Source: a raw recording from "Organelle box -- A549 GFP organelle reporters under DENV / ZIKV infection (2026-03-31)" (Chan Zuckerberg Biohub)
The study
The archive filmed live A549 human lung adenocarcinoma cells, each well carrying one GFP-tagged organelle marker (SEC61B, TOMM20, EEA1, PEX3, CLTA or RAB11A), in two uninfected wells, one Dengue-infected well and one Zika-infected well. It forms a collection of organelle reporters over time with and without virus.

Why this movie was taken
It is one uninfected control field, from well A5, for comparison with infected fields carrying the same marker; it was not chosen for any event. Left panel: GFP-tagged CLTA, a marker for clathrin-coated vesicles, as a maximum projection that may not span the cells' whole depth, shown with gamma 0.7; the brightest parts can saturate. Right panel: label-free phase of the same field, one plane, reconstructed from brightfield. Spinning-disk confocal, 0.352 µm per pixel. There are only 4 frames, at 0, 6, 12 and 18 h after the first, so cells can move, divide or detach unseen between frames. Filming began a few hours after virus was added to the infected wells. Bleaching, drift and focus are not corrected.

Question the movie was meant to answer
In uninfected cells, how do the distribution and brightness of the clathrin marker, and the cells' shape, number and arrangement, compare across 18 h?

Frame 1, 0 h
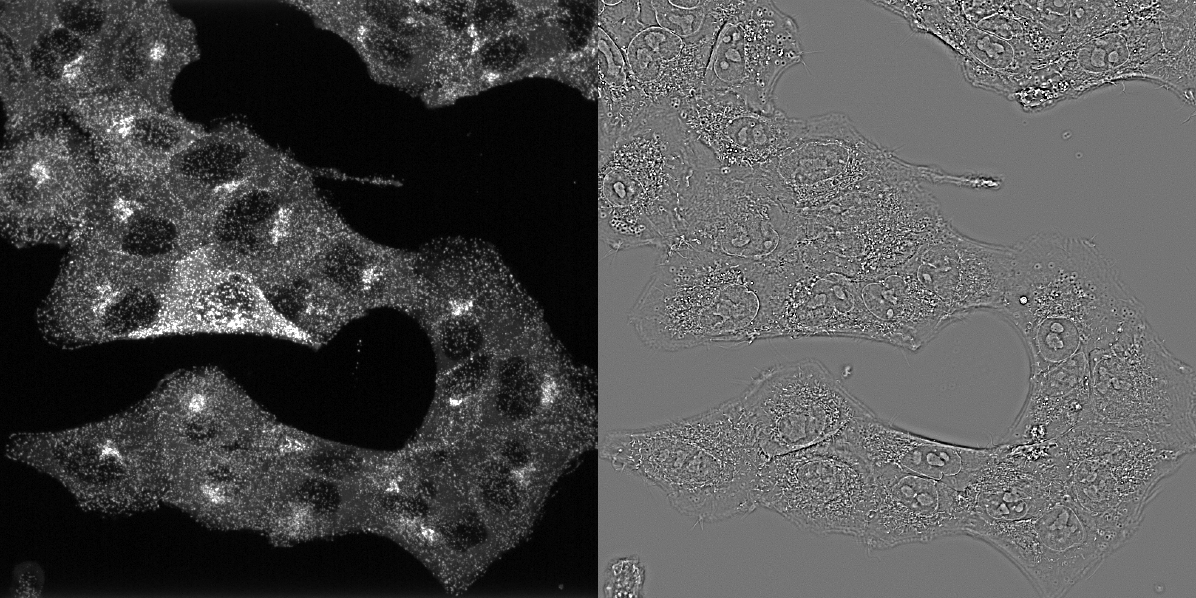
These A549 cells, a lung epithelial line, keep up a constant membrane traffic that depends on clathrin. Triskelia of heavy and light chains, here including GFP-tagged CLTA, assemble into coats that bud cargo inward at the plasma membrane and sort it at the trans-Golgi network and endosomes. In other work, Dengue and Zika viruses commonly enter cells by clathrin-mediated endocytosis, so this uninfected well shows how the marker and cells behave over 18 h without virus.

The cells now look like healthy, interphase epithelium. They form flat, cohesive islands around bare substrate, and phase shows intact nuclei with prominent nucleoli and granular cytoplasm. CLTA marks both expected pools: fine puncta across each cell, probably coated pits and vesicles, and a dense cluster beside most nuclei, probably the trans-Golgi and recycling endosomes. Puncta over the dark nuclei likely lie on the membrane above or below, merged by the projection. Diffuse signal between puncta probably includes unassembled clathrin.

One cell at a concave, free edge is much brighter than its neighbours, most simply because it expresses more tagged CLTA, though its thickness could add signal. Another extends a thin, puncta-bearing process into the gap, either a protrusion or a retracting tail; one frame cannot tell which.

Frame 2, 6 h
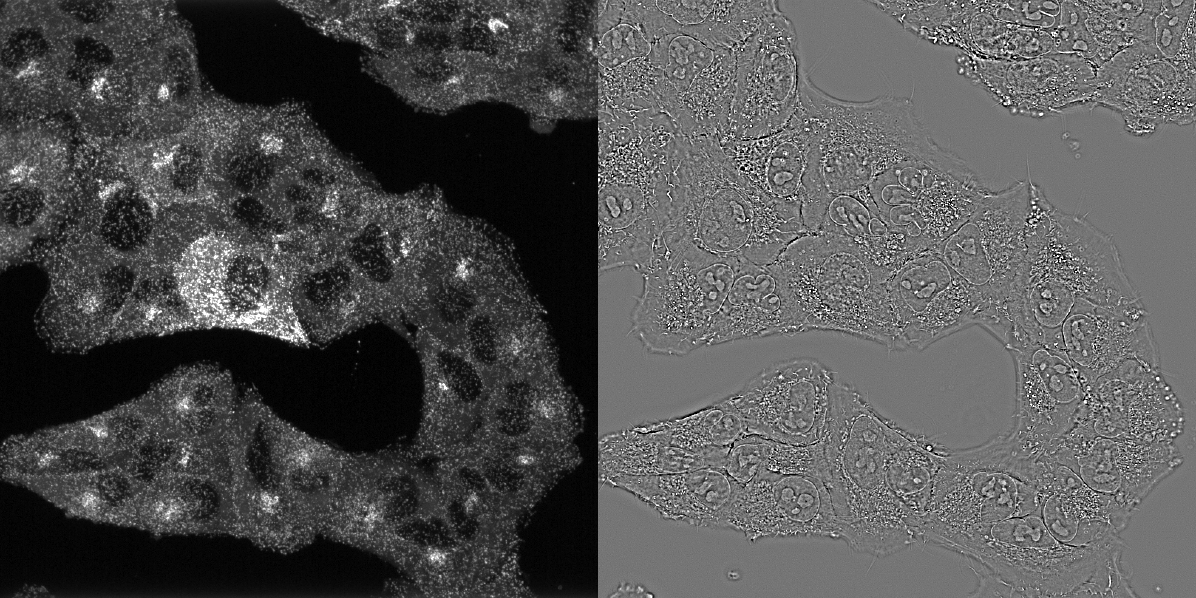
The epithelium is growing and spreading, while its clathrin traffic looks much the same. Cell cover has risen from about 59% to 68% of the field. In the left lobe of the sheet's lower arm, about six nuclei, most of them smaller and closely spaced, stand where three large ones were clear before, and six juxtanuclear CLTA clusters stand where there were three. A doubling like this most likely reflects division between frames, although no mitotic cell was caught and cells could also have moved in from beyond the field. Along the upper gap, cells have pushed broad lamellae over bare substrate, and the sheet's edge now reaches about where the thin process ended. That process is gone, either retracted or absorbed by the advancing edge.

CLTA still marks scattered puncta and compact juxtanuclear clusters, so both pools have been kept or rebuilt through any divisions. The bright cell remains bright despite changing shape, which favours higher expression over thickness. A short row of puncta on the bare substrate has stayed in place, probably membrane left by a retracting cell. One central cell appears to have a lobed or fragmented nucleus, possibly from an abnormal division.

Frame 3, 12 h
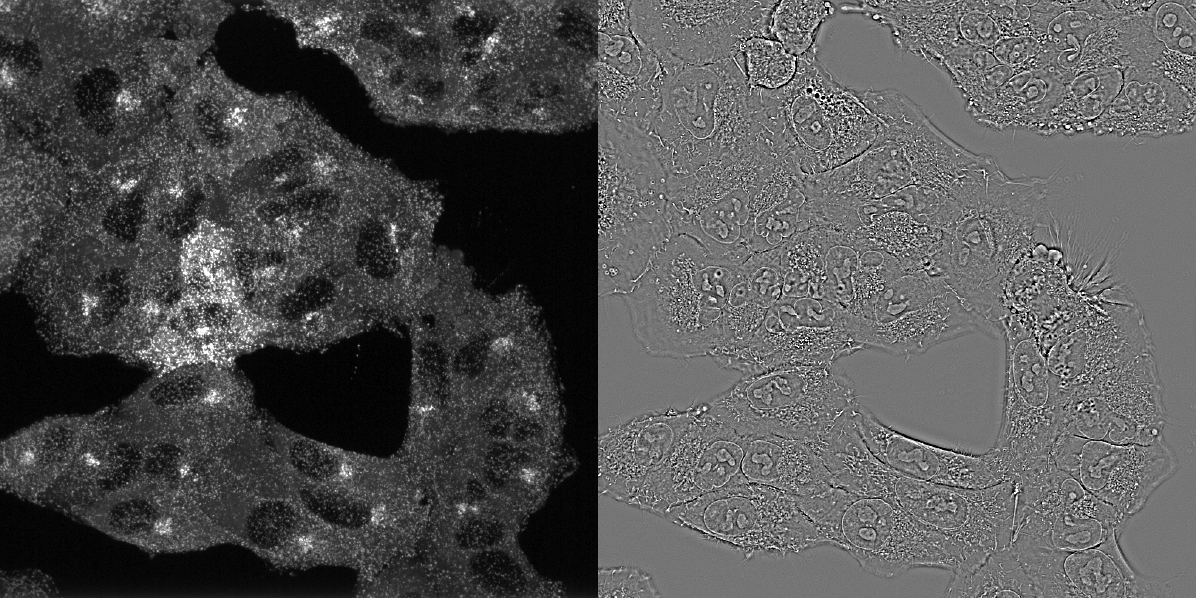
The epithelium keeps closing its gaps, now covering about 74% of the field. The main sheet was already C-shaped, and its lower arm has met the upper one beneath the bright cell, cutting the bay between them into an open inlet and an enclosed, roughly triangular hole. The separate upper island has also joined the sheet at one end of the upper gap. Crawling lamellae and growth in cell number probably both contribute. Two compact, rounded cells near that junction may be newly divided daughters, though no division was caught.

Along the outer edge, one region has gone against this trend: phase shows a wrinkled, blebbing cell with fine fibres fanning over newly bare substrate, while its CLTA signal is diffuse with few puncta. The fibres are probably retraction fibres left as the edge pulled back. Early death, stress or rounding for mitosis could each explain it.

Elsewhere CLTA keeps its puncta and juxtanuclear clusters at similar brightness. The bright cell has stretched and stays bright, further supporting high expression. Phase suggests two nuclear outlines within its bright area, so it may have divided, but an overlapping neighbour is possible.

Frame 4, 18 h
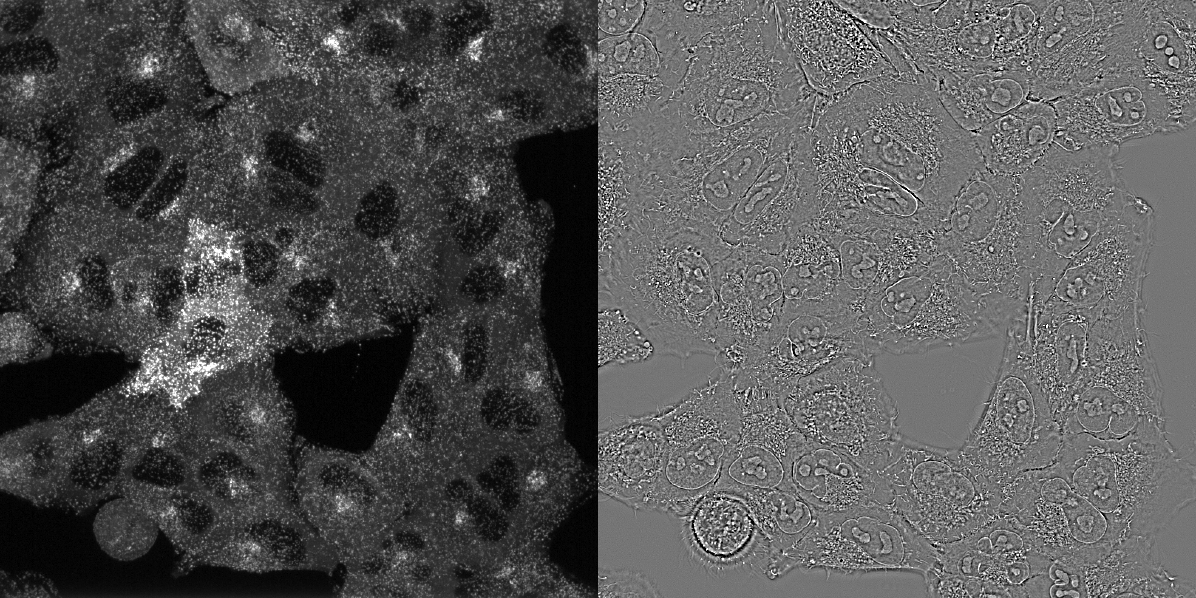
The epithelium is now close to a continuous sheet, covering about 85% of the field. Cells from both sides have closed most of the upper gap, and the enclosed hole has shrunk by about a quarter, from roughly 1,830 to 1,360 µm², because its two side margins moved in by up to about 10 to 13 µm. Its upper edge crept only about 2 µm toward the puncta still left on the substrate, and its lower edge hardly moved. Spreading and added cells probably share the work.

The wrinkled, blebbing cell is no longer recognisable, and flat cells with intact nuclei cover its site. It may have respread, divided, or detached and been replaced, so lasting damage to the sheet is ruled out but its fate is not.

At the lower margin another cell has become a sphere about 23 µm across, with mostly diffuse CLTA and no juxtanuclear cluster. Fine fibres radiate from it over the substrate, probably retraction fibres that keep it anchored. This best fits mitosis, when the Golgi disperses, but no chromosomes are clear; rounding before detachment, or blur from its height, remains possible.

The bright region now contains two well separated nuclei, suggesting sister cells that inherited high expression. Elsewhere, puncta and juxtanuclear clusters persist, and the typical cell is only modestly dimmer, so clathrin organisation appears stable as the uninfected sheet expands.

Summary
A549 cells use clathrin coats to take up cargo at the plasma membrane and to sort it at the trans-Golgi and endosomes, and they keep this machinery running while they migrate and multiply. At 0 h, a C-shaped sheet and a separate upper island leave bare substrate between them. CLTA marks scattered puncta, probably coated pits and vesicles, and dense juxtanuclear clusters, probably trans-Golgi and recycling endosomes. By 6 h, broad lamellae have advanced into the upper gap, and the left lobe of the sheet's lower arm holds about six nuclei instead of three, most likely through unseen divisions. By 12 h, the two arms of the sheet have met, enclosing a triangular hole, and the upper island has joined at one end, while one edge cell is wrinkled and blebbing over probable retraction fibres. By 18 h, most of the upper gap has closed, the hole is about a quarter smaller, and intact cells cover the blebbing cell's site. Both CLTA pools appear in most cells at every time point. The blebbing cell at 12 h and a rounded cell at 18 h are exceptions, with largely diffuse signal and no clear cluster. One strongly expressing region stays bright throughout.

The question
Partly answered. All four frames show that CLTA keeps its puncta and juxtanuclear clusters, with large differences between cells. Typical cell signal falls by about 13% over 18 h, and by 10 to 14% in three other uninfected fields, so the drop is common to controls. Bleaching, focus and thinner, spreading cells could each cause it, and the brightest areas can saturate. Detected puncta per cell area fall only about 7%, part of which may follow the dimming. Most cells stay flat and cohesive. Cell cover rises from about 59% to 85% of the field, while nuclei rise from roughly 30 to a little over 40 by eye. Cell number has therefore grown about in step with covered area, and the sheet has filled its gaps without clearly becoming denser. Division, migration and loss cannot be separated at 6 h intervals. Wrinkling over retraction fibres and rounding with diffuse CLTA also occur without virus, here and in other uninfected fields, so neither alone indicates infection. A few control fields, some from the same well, cannot define the normal range.

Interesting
First, high CLTA signal persists in one cell at 0 and 6 h, in an area with perhaps two nuclei at 12 h, and in two well separated nucleated parts at 18 h. This could be inherited high expression; persistence is clear, inheritance only moderately likely. Frequent imaging with a nuclear marker would trace the lineage, and transferrin uptake would test whether extra CLTA alters endocytosis.

Second, a short row of CLTA puncta stays on bare substrate from 0 to 18 h. It may be membrane left by a retracting cell. In other cells, retraction fibres often break off and remain as footprints, but they carry hardly any of the clathrin adaptor AP2 (PMC10920918), so the presence of CLTA here needs explaining. I am confident it persists, but unsure what it is. Membrane dye, integrin staining and photobleaching would show whether it is membrane-bound and still exchanges clathrin.

Third, some cells contain closely paired or lobed nuclei, notably at 6 and 18 h. They could be recent daughters, overlapping cells, or binucleate cells from failed cytokinesis. My confidence is low. DNA and cell-border labels, filmed every few minutes, would distinguish these.

